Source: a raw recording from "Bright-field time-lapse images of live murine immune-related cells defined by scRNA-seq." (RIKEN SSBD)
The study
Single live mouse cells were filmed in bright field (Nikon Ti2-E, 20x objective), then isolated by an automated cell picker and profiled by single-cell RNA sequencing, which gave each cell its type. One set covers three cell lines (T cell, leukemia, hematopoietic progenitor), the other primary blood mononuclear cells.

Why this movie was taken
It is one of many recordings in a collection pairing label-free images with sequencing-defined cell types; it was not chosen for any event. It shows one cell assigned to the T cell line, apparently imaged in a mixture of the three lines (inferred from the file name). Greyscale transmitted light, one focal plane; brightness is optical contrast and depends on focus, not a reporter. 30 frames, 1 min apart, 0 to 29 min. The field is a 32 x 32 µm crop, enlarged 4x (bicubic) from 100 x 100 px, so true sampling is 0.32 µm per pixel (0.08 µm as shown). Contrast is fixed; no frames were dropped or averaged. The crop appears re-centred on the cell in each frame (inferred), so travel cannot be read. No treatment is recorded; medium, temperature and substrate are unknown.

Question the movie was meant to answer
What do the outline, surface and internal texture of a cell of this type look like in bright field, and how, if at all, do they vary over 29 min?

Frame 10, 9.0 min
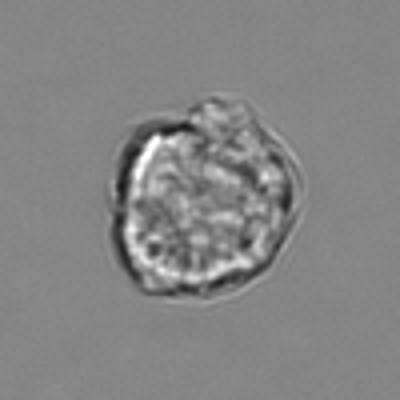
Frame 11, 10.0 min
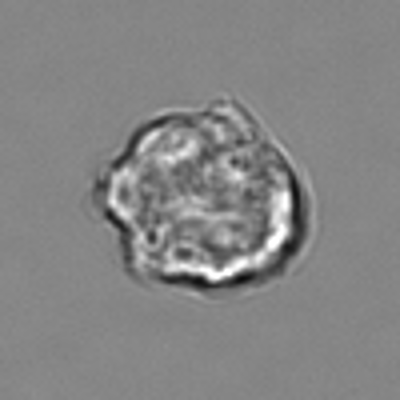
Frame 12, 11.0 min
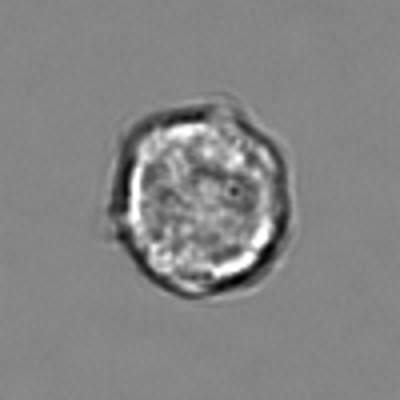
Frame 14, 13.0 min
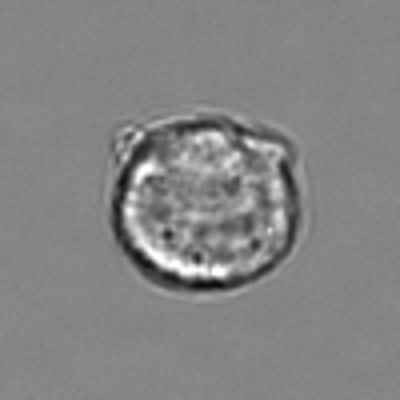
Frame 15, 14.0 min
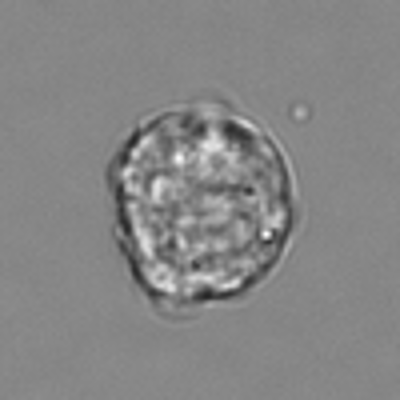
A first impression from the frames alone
Protrusions cluster on one side of the cell, suggesting a hidden cortical polarity. Seen: from 9 min most large lobes, folds and caps arise within one half of the margin. Examples are the lobe at 9, the crumpled bulges at 12-13, the cap at 14, the bleb and ragged lobe at 15, the folds at 19, the lobe at 21, the gap at 27 and the lobe at 28 min. The opposite half mostly stays smooth, and dark bodies lie inside it. Exceptions are the flap at 16 min and a spur and small blurred folds at 22 and 25 min, and the lobe at 22 min lies nearer the middle. Inference: the round cell may keep a weak or actin-active sector for about 20 min without forming a tail. This challenges my summary statement that no stable polarity emerged. Loose surface contact, flow or a steady tilt could give the same bias.

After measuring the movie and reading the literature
Protrusions favour one side of a round T cell
For about 20 minutes one round mouse T-line cell made most of its short-lived bumps on its upper-left side without net travel that way, but three sister cells failed the same matched test, so this is a one-cell bias of unknown cause and not shown to be polarity.

Against the broader claim first: in matched marking, 1 of 4 T-line cells shows the bias, the one chosen for it, and 0 of 3 sisters do. The tests that would show polarity, a cortex or centrosome marker and a z-stack, cannot be run here. The travel test could be run and gave no support.

In this cell the one-sidedness is visible. Its outline changes every minute, with spurs, lobes and folds that seldom survive to the next frame. In frames 10-30 the contour excess points to upper left (133 deg, R=0.57, p about 0.01; 0.003-0.004 with block rotation), and scanning over start times gives p=0.0035. Marks on shuffled, rotated and mirrored frames agree: 30 of 40 in one half, p=0.00015, though the marker had seen the movie. The whole-movie contour test is not significant (p=0.07-0.18), peak-only tests give 0.07-0.10, and earlier protrusions point elsewhere.

The stated geometry is wrong. Dark bodies average 243 deg, so protrusions arise on a flank, and 21 of 40 lie in the half opposite the recurrent body, as chance predicts. The body's stable angle argues against in-plane turning.

Could handling of the raw data produce it? The movie is not averaged and no frames were dropped. Cropping recentres the cell but does not rotate it, and angles were measured from a circle fitted per frame. Real lobes pasted at twelve angles were recovered almost equally, so contour masking is unlikely. One focal plane remains a limit: rim contrast is uneven, and lobes above or below focus are invisible.

Crop motion was recovered from the fixed background. In frames 10-30 the cell ended 3.2 um right and 1.5 um up, not along its protrusive side, and protrusion predicted neither the next nor followed the previous step. Stage jitter could hide small moves.

By contour, plate6_84 leans to another side over its whole movie, but in the matched window only when frames are treated as independent; unweighted statistics give scattered hits elsewhere. I put a cell-intrinsic transient region at 40%, chance and selection 30%, tilt or contact 25%, flow or optics 5%. Cause is untested.

The nearest paper opened is PMC4328143, where suspended zebrafish cells become one-sided without a gradient, but as fast stable-bleb cells. What is left as new is one cell whose protrusive sector recurred without lasting lobes or net travel. Resting CCRF-CEM cells mostly lack molecular polarity (PMC2808253), which cautions against reading it as hidden polarity. The record reports nothing on this.

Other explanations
(1) Chance plus selection, about 30%. FOR: the cell, window and axis were chosen after viewing; 0 of 3 matched sister cells; whole-movie p=0.07 or worse; four-fold correction for cells takes contour p of about 0.01 to about 0.05. AGAINST: scan p=0.0035 and marking p=0.00015 (partly blind).
(2) Uneven contact or a steady tilt of the cell, about 25%. FOR: rim contrast is strongest at 224 deg in frames 10-30 (amplitude 0.21); one plane cannot exclude it. AGAINST: its axis is ~90 deg from the protrusions, and pasted lobes were not masked there. Lobes out of the focal plane were not tested.
(3) Shared flow or optics, about 5%. AGAINST: plate6_84 leans ~238 deg and no net travel along the axis here. But plate5_19's non-significant mean (~161 deg contour) is near 133, and these cells come from other plates, so a local flow in this well is not strictly excluded.
(4) In-plane rotation as a cause: disfavoured by the stable dark body; rolling out of plane not tested.

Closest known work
Nearest: PMC4328143 (opened, passages), zebrafish progenitors in suspension polarise spontaneously from random blebbing without external gradients. Same: one-sided protrusion in a round cell without a known cue. Differs: LPA/contractility driven, one stable bleb, highly motile. Left as new: only a single-cell example of a recurrent, non-persistent sector without net travel in a mouse T-line cell.
PMC2808253 (opened): unstimulated CCRF-CEM cells lack polarised F-actin and most lack polarised phospho-ERM; nocodazole-treated cells bleb while uropod proteins still cluster. Differs: human cells, drug, fixed staining for polarity. Its resting-cell result speaks against assuming hidden polarity here.
PMC9337749 (opened): review, linkers and actin bias blebs to the front of migrating cells.
PMC5532237 (opened): geometry and an adhesion gradient predict bleb sites in confined chemotaxing Dictyostelium.
PMC7028084 (opened): Arp3-depleted CD8 T cells are rounder and bleb at the leading edge.
PMC7073024, PMC3619129 (not opened): leads on ERM polarity.

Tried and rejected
Coarse segmentation too generous, replaced. Automatic dark-spot detection also picked rim pieces; manual marks used. Dark-body-opposite axis rejected. Protrusion as predictor of travel not supported in this cell; in plate6_84 protrusion versus next step was 0.48, p=0.06, suggestive only, with imperfect closure (25/28, 24/27). Masking by rim contrast rejected for the contour method. Repeat in sister cells not found. Background registration scores were low in many plate4_58 and some plate15_76 steps; those trajectories unused. plate10_33 and plate2_22 not opened (limit of 5).

